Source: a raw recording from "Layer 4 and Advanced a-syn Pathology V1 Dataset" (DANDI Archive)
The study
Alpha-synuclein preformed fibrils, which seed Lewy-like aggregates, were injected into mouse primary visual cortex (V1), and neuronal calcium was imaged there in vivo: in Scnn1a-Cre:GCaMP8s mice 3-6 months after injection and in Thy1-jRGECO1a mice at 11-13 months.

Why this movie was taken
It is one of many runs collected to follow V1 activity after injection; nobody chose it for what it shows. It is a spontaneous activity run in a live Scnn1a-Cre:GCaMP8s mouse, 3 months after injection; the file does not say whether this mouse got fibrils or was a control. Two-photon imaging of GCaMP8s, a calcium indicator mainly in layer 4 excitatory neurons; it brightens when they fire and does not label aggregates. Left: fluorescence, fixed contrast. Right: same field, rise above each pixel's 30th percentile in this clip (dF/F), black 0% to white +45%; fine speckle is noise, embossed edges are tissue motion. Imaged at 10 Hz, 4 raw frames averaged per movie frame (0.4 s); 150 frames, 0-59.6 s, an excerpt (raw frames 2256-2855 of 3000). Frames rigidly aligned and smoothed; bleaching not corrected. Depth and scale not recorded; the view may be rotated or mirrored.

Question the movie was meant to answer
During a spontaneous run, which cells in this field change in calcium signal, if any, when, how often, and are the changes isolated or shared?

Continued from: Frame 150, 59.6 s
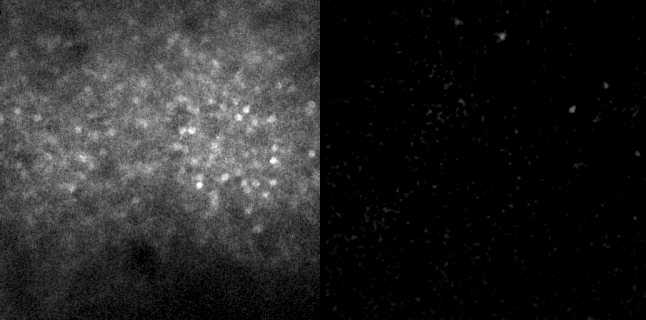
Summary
Layer 4 excitatory neurons receive thalamic input and excite one another, so they can fire without a stimulus. Spikes admit calcium, GCaMP8s brightens, and the signal fades as calcium is cleared. Over 60 s, mostly small, changing sets of neurons were active. A few upper and upper-right somata were raised at 0-2 s, and five left-side somata rose together at 4.0-4.4 s. One central neuron then dominated from 6.8 to about 13 s. A lower neuron fired at 12.4-13.2 s and, from 14.4 s, led two neighbours into a shared peak at 15.2 s; they weakened after about a second, but it stayed raised to 32.4 s, with brief dips and a partial lull at 24-28 s. About five upper neurons rose briefly at 22.4 s. The active set changed after 33 s, with an upper-left neuron strongest at 39.2-40.0 s, two right-side neurons rising together at 44.8 s, two distant neurons climbing together to 49.6-52 s, and the same upper-right cell peaking again at 57.6 s. The whole field also rose and fell, from about 11% below to 18% above its resting level. Apart from a clear movement at 3.6-4.4 s, the pattern of somata hardly changed with it, so shared neuropil activity is at least as likely as movement or refocusing. In other V1 imaging, neuropil fluctuates coherently over at least 200 micrometres [PMC5519560].

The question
Partly answered. Individual somata clearly change. Most events are staggered and involve one or a few cells, and several cells return. The active cell of the upper-right pair has about eight episodes (0-1.6, 22.4, 24.0, 32.0, 44.8, 50.8, 55.2 and 56.8-59 s). The lower-left cell fires briefly at 2.0, 22.8 and 38.8 s, each time without its neighbours. The left-side cell fires at 12.0 and 49-52 s, and the lower neuron is active for most of 12-32 s. Local sharing is best supported at 4.0, 8.4, 22.4 and 44.8 s, with overlapping recruitment at 15.2 s. Exact rates cannot be given, because only 60 s are seen and weak events can hide in the diffuse changes. Those changes are field-wide, often strongest in one region, and similar in size in another run of this mouse and larger in a different mouse; their cause is not proven, since small axial movements, excitation changes or blood-volume changes cannot be excluded. No frame shows most somata bursting together. The clip cannot show any effect of fibrils.

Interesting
First, a few neurons hold raised calcium for five seconds or more. This could mean sustained spiking from persistent input or high excitability, or slow calcium clearance. I am fairly sure of the long signals, less of their cause. Cell-attached recording during imaging would separate spiking from clearance.

Second, partners are selective. The upper-right cell and a soma a few cell widths away rise together at 44.8, around 50.8 and around 57 s, more closely than expected from shifting one trace in time, while the bright cell touching its side stays quiet through those bursts. They may share input that the adjacent cell lacks. Confidence is moderate, from few events. Faster imaging over many runs, tested against shuffled event times, then holographic stimulation of single cells, could test this.

Third, several of the brightest somata show little rise for long periods, for example at 0 and 59.6 s. They may carry more indicator, have high resting calcium, or fire steadily, which a percentile baseline would hide. The mismatch is clear, its cause uncertain. A co-expressed calcium-independent fluorophore, nuclear-filling checks and lifetime calcium imaging could distinguish these.

